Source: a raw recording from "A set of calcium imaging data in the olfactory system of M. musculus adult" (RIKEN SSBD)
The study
In vivo two-photon GCaMP imaging of the adult mouse olfactory system (sensory neuron cell bodies, their axon terminals in glomeruli, and mitral/tufted cells), comparing activity during nasal airflow and during odors at several dilutions.

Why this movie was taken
It is one of many odor trials, not chosen for what it shows. A living, tracheotomized mouse expresses GCaMP3 (brighter when calcium rises) in olfactory bulb mitral/tufted cells; that these are dendrites in glomeruli is inferred. Odor: octylamine 1:100 for 12 s (name and dilution inferred from the label 'Oct100'). Artificial sniffing, one cycle per 0.6 s (inferred). Stimulus times are not recorded; onset near 55 s is only inferred from sampled trials of the series. Both panels show the same 378 x 24 µm strip, 0.66 µm per movie pixel. Top: fluorescence, lightly smoothed. Bottom: dF/F against the 48-53 s mean, 4 µm blur: black no change, red +30%, yellow +80%, white +150% or more, blue -25%, cyan -50%. 286 frames, 0.098 s apart, each averaging 3 scans, from 48.0 to 75.8 s of an 81 s recording. No motion or bleaching correction; detector offset not subtracted, so dF/F size is approximate.

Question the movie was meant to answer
Does mitral/tufted calcium change around the odor period, and if so where, when and in which direction?

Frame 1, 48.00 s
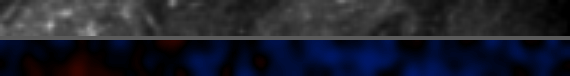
Mitral and tufted cells are the output neurons of the olfactory bulb, and each normally sends one apical dendrite into a single glomerulus. There its tuft receives glutamate from the axons of sensory neurons that share one odorant receptor, while periglomerular and other local interneurons inhibit or gate that input. Neighbouring glomeruli therefore carry different receptor channels, and one odor can excite some, suppress others and leave the rest unchanged. GCaMP3 reports calcium entering the dendrites with synaptic drive and spikes, too slowly to resolve single spikes.

The resting fluorescence shows several textured patches of neuropil, roughly 100 µm across and parted by darker gaps, which fits a row of glomeruli; the strip is too narrow to show their full outlines. One end patch is brightest and holds small puncta, probably dendritic branches, although brightness also depends on expression and focus.

The tufts are now in their pre-odor state, with artificial sniffing presumably driving air alone through the nose. Calcium is slightly above its baseline mean in part of the brightest patch and slightly below it across much of the rest. These small deviations could be ongoing or sniff-linked activity, or noise. The experiment asks whether octylamine, an amine, will push particular glomeruli up or down.

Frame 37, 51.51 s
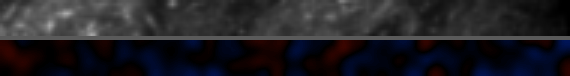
The tufts stay in their pre-odor state, but two of the presumed glomeruli are not silent: the middle one and the dim end patch pulse weakly together about every 0.6 s, the inferred sniff cycle. The middle patch swings by about 5-8% dF/F and the end patch by about 3-4%, while the brightest glomerulus and the dark gap show no clear rhythm. The deficit in the middle patch at the start was part of this pulsing, since it recovered and returned several times before the patch rose about 7% at 49.6 s, along with the neuropil beside it. No glomerulus shows a sustained rise or fall.

Olfactory sensory neurons are thought to be driven by moving air even without odor, at least partly through mechanosensation (PMC7378796), so airflow probably paces these two receptor channels through their sensory axons. Traces of odor left in the airway or tubing could do the same. Tissue motion is a poor explanation, because the puncta hold their places and the neighbouring patches do not pulse. Any effect of octylamine must exceed this small airflow-like rhythm, preferably following one glomerulus's outline.

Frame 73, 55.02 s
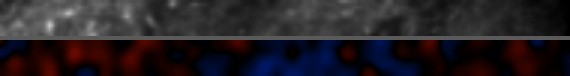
The mitral and tufted tufts show no clear odor response yet, and the middle glomerulus and dim end patch keep only a faint pulse near the 0.6 s sniff period, now about 3-5% dF/F. Slower drifts are equally small. The middle glomerulus sat about 3% low near 53.3 s, calcium edged a few percent above baseline across much of the strip around 54.4 s, and the middle one has been 2-3% low again for roughly half a second. The brightest glomerulus meanwhile gains about 5% at 55.0 s.

The broad rise precedes the inferred odor onset, so shared spontaneous or airflow-driven input is a likelier cause than octylamine, though that onset is uncertain. The split between the brightest and middle glomeruli could reflect excitation in one and local inhibition in its neighbour, but both changes are within the size of earlier fluctuations. The tissue does not move measurably. If the odor is acting, the difference should grow, persist and follow a glomerulus's outline.

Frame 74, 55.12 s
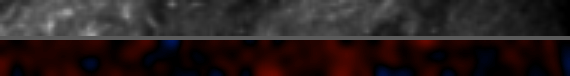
Calcium in the middle glomerulus turns upward, from about 3% below its mean to about 5% above it in one frame. Averaged over the whole patch this is a jump of roughly 8%, nearly twice any earlier frame-to-frame change there, so pure photon noise is an unlikely explanation. The brightest glomerulus loses part of its small lift, and the dim end patch stays near 2%, so the split seen at 55.0 s has reversed. That weakens the idea of local inhibition beside excitation.

GCaMP3 can brighten within about this time when calcium enters, and each frame averages three scans, so the rise could be the first moments of synaptic drive from sensory axons. It could also be another pulse like the one at 49.6 s, whose peak was as high. The level is still far below 30% and no lasting response is established. Calcium that keeps climbing within this glomerulus's borders would point to odor arrival.

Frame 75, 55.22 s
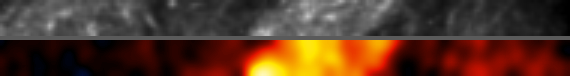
The mitral/tufted tufts of the middle glomerulus have abruptly filled with calcium, the first large event of the recording. Within one frame dF/F climbs from about 5% to roughly 50-80%, and above 100% in a hot spot at one edge. The active zone is about 90-100 µm wide and stops sharply at the neuropil's borders, as expected if one receptor channel is driven. The brightest glomerulus stays near baseline with its puncta in place, which argues against tissue movement. The dimmer patch on the other side rises only to about 15-20%.

Such a fast, nearly whole-tuft rise suggests a synchronous volley from sensory axons, probably amplified by external tufted cell bursts, glutamate spillover and dendritic coupling. The hot spot may be a strongly driven or densely labelled dendrite. Timing fits octylamine's inferred arrival, although a spontaneous burst is possible until the activity persists or repeats. The faint rise at 55.12 s was probably its start.

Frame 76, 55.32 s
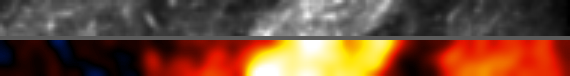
Calcium is now rising in more than one glomerulus, so octylamine's presumed arrival is recruiting several receptor channels rather than the single one my last note stressed. The middle tufts keep filling, from roughly 50-100% to about 80-150% dF/F. The dim end patch climbs from at most 30% to roughly 30-50% across most of its width. The gap between these two stays near baseline, so blur or scattered light from the middle glomerulus cannot easily explain the end patch's rise.

Near-synchronous rises of different size suggest a shared inhaled stimulus driving sensory inputs of different sensitivity, although an airflow-locked or spontaneous burst remains possible. The neuropil between the middle and brightest patches also reaches about 30%, patchily. It may be another weakly driven glomerulus or partly spread from its neighbour. The brightest glomerulus remains close to baseline, and its small negative patches are too weak to call inhibition.

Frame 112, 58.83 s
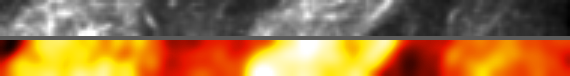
Octylamine now appears to drive the glomeruli in two modes, with fast glomeruli pulsing at every sniff and a slow one that mainly integrates. The middle tufts and dim end patch rise and fall together every 0.6 s. The end patch swings between about 50% and 75% dF/F around a mean near 60-66%, and the middle one by at least 20-30% below a display ceiling. This is the pre-odor rhythm several times enlarged, so each artificial inhalation probably delivers a fresh volley through the same sensory axons, which calcium clearance only partly erases before the next.

The brightest glomerulus is a late responder: its tufts climb over successive sniffs from near zero to about 30% by 56.5 s and roughly 80% now, with only a small ripple. Its puncta brighten in place, arguing against movement. The middle tufts peaked early, exceeding 150% across much of their width by 55.9-56.5 s, then eased. An interior zone, weaker from the start, has fallen further behind a bright, probably dendritic border band. The neuropil beside them peaked near 56 s and fell to about 40%.

The slow ramp probably reflects less sensitive receptors as odor accumulates in the mucus; waning local inhibition could contribute. Receptor adaptation or presynaptic inhibition may explain the middle decline. Bleaching cannot explain such divergent courses.

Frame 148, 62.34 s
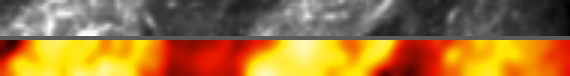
The glomeruli have passed from recruitment into sustained drive, still paced by the sniffs. The late, brightest glomerulus stops climbing: its tufts peak near 90% dF/F at about 59.5-60 s, then ease slightly to the low 80s with little ripple. Synaptic drive and calcium clearance may nearly balance there. The middle tufts ease from a sniff average of about 120% to about 105%, mostly by 60.6 s, while each sniff swings them by about 35-40%, from roughly 90% to 140%. They therefore remain the stronger responder on average, although in a trough, as now, they look similar to the brightest. The neuropil between them falls to about 30%.

The interior zone of the middle glomerulus averages about 75% against about 110% in the border band, a ratio that has stayed steady since 58.8 s. Its weakness is thus a standing difference rather than continuing local adaptation. Different dendrites or labelling, or local periglomerular inhibition, could cause it.

The dim end patch starts a real climb from about 61 s: its sniff average rises from about 66% to 80%, and both peaks and troughs move up. Persistent, diverging responses still favor odor drive over bleaching or a dwindling odor supply.

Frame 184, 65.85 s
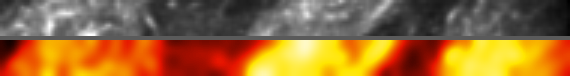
The brightest glomerulus is losing drive while the dim end patch gains it, so any balance between drive and clearance in the brightest one was temporary. Its tufts stay near 80% dF/F until about 63.5 s, then fall over successive sniffs to roughly 50-55%, with puncta still in place. The end patch climbs from a sniff average of about 80% to about 96%, higher in its core, and still swings by about 27% with each inhalation. The middle tufts pause in their decline near 107% until about 63.4 s, then slip slowly to about 96%. They keep their 40% sniff swing and their weaker interior zone.

A weakening odor supply should lower all the odor-driven glomeruli and shrink their pulses. The opposite trends and undiminished pulses point instead to processes specific to each glomerulus. Receptor adaptation, presynaptic inhibition of sensory axons or growing periglomerular inhibition could dim the brightest. In other mouse work, lasting habituation of glomerular responses after a 30 s odor was traced mainly to reduced peripheral input (PMC4585128). Slow odor accumulation or relief from inhibition could lift the end patch. Inhibition passing between glomeruli is possible, but simultaneous changes alone cannot show it.

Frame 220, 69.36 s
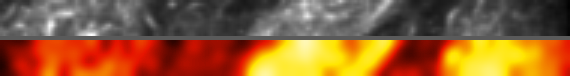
The odor-driven glomeruli change together at about 67 s, close to where a 12 s pulse starting near 55.2 s should end. Within about one to two sniffs calcium steps down in the brightest glomerulus (48% to 38%), the end patch (about 102% to 91%), the middle tufts (96% to 90%) and the weak neuropil between (24% to 18%). The end patch also stops pulsing: its swing shrinks from about 25% to 6-8% by 69 s, although its average stays near 87%. The middle tufts still swing by about 30-35% around 85%.

The shared step and lost pulses suggest that fresh odor no longer arrives with each inhalation. The artificial sniffing has not stopped, because the middle glomerulus still follows its rhythm. GCaMP3 alone cannot hold the remaining signal, since indicators of this class typically decay at 1-5 per second (PMC4630588) and the middle tufts lose tens of percent within half a sniff. A steady source, probably octylamine retained in mucus and acting on sensitive receptors, could keep the end patch active without pulses. Sustained firing after the odor is possible.

The brightest glomerulus had been declining since 63.5 s, so adaptation or inhibition probably started its fall; after the step it levels near 37%.

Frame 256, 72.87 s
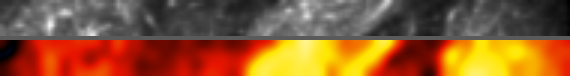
The tufts of the middle glomerulus and the dim end patch remain strongly active nearly six seconds after the inferred odor end, but their drive is turning from pulsed to steady. The middle glomerulus eases from a sniff average of about 85% dF/F to about 80%, while its sniff swing shrinks from about 30% to 13%. The end patch drifts from about 87% to 78%, and its pulses are now as small as before the odor.

This pattern fits octylamine leaving the inhaled air while some stays in the mucus, where it would drive high-affinity receptors almost continuously. The middle channel may keep its pulses longer because each sniff still moves or redelivers a little odor. Self-sustained mitral/tufted activity could hold the end patch up, but would not easily explain the middle glomerulus's continued sniff-locking.

The brightest glomerulus stays near 37% until about 71 s, then slips to about 28%, as a less sensitive, late-recruited channel losing drive might. Its outer margin hovers within a few percent of baseline, no lower than its pre-odor fluctuations, so it gives no evidence of inhibition. The neuropil between the brightest and middle glomeruli stays near 17-20%. The tissue shifts by about 1.5 µm for two frames at 72.6 s and returns, too briefly to explain these trends.

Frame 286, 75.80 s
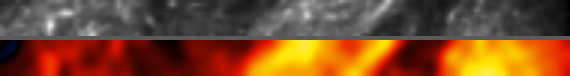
The tufts lose drive together again, in a second shared decline after the step near 67 s. From about 73.2 s the middle glomerulus falls from a sniff average of about 79% dF/F to 61%, faster than at any time since the early peak, with its interior zone near 40-45% and its border band near 70%. The dim end patch eases from about 77% to 68%. The brightest glomerulus falls to about 19%, and the neuropil beside it to about 12%. The middle sniff swing is down to about 8%, close to its pre-odor size.

A common fall with fading pulses fits octylamine clearing from the mucus or tubing, with high-affinity receptors probably leaving saturation last. Adaptation could add to this, and an unrecorded change in airflow is possible. Bleaching should not set in so abruptly, and steady puncta argue against large movement, though slight focus drift remains possible.

Mitral/tufted calcium therefore rises in several glomeruli with distinct timing, and two remain strongly active at the end, when their drive has become mostly steady rather than sniff-locked. No convincing suppression appears: the outer margin ends only about 2% below baseline, within its earlier fluctuations.

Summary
Mitral and tufted cells each send an apical dendrite into a glomerulus, where sensory axons sharing one odorant receptor excite it and local interneurons restrain it. GCaMP3 reports the resulting calcium.

Before 55.1 s the middle glomerulus and dim end patch pulsed by only 3-8% dF/F every 0.6 s, the inferred sniff cycle. At 55.22 s the middle glomerulus filled with calcium within about a tenth of a second, and by 55.32 s the end patch was rising strongly too. Both then pulsed with every sniff, by up to 40% and about 27%. The middle tufts exceeded 150% near 56 s and eased to a sniff average near 100%. The brightest glomerulus climbed over successive sniffs with little ripple, peaked near 90% at 59.5-60 s and declined from 63.5 s, while the end patch rose to about 100% by 67 s.

At about 67 s, near the inferred odor end, calcium stepped down in all of them and the end patch nearly stopped pulsing. The middle and end tufts stayed active, with fading pulses, and fell further after about 73.2 s. Receptor sensitivity, adaptation, local inhibition and retained octylamine probably shaped these courses, but calcium alone cannot separate them.

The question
The movie answers largely. Where and in which direction are clear: calcium rises in at least three presumed glomeruli, while the gap between the middle and end patches reaches only about 20% (58.83 and 65.85 s, against 48.00 and 55.12 s). Timing is also clear: abrupt onset at 55.22 s, delayed recruitment of the brightest glomerulus, opposite trends by 65.85 s, a shared step near 67 s and incomplete recovery at 75.80 s. No convincing suppression appears; the outer margin ends within its pre-odor fluctuations.

Attribution to octylamine is strong but not proven. Three other octylamine trials of this series show the same sequence, with onsets at 55.0-55.6 s and the same change near 67 s, so a spontaneous burst is very unlikely. Stimulus times are still unrecorded and no air-only trial was compared. The peak sniff-averaged response of the brightest glomerulus varied about fourfold between these trials, perhaps with focal plane, and dF/F is approximate, so amplitudes should not be compared closely.

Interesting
1. The two glomeruli that respond fastest to octylamine already pulse at the sniff rate before it, while the late one does not. Airflow may drive their sensory neurons mechanically, as proposed in other work (PMC7378796), or they may be sensing traces of octylamine. The rhythm is fairly certain, its cause is not. Image before any odor has been used, vary or stop the airflow, and log nasal pressure.

2. After about 67 s the end patch keeps a high average but loses its pulses, and the middle one loses them more slowly. Retained odor acting steadily on sensitive receptors seems likelier than self-sustained firing, with moderate confidence. Record odor concentration in the nose with a photoionization detector, log valve times, and image sensory axons and tufts together for longer.

3. The brightest glomerulus responds late, barely pulses and fades first, as the end patch still climbs. This could reflect receptor sensitivity and adaptation, or inhibition between glomeruli. I am confident of the time courses, not the cause. Repeat across dilutions, image sensory terminals in the same glomeruli, and block presynaptic GABA-B receptors.

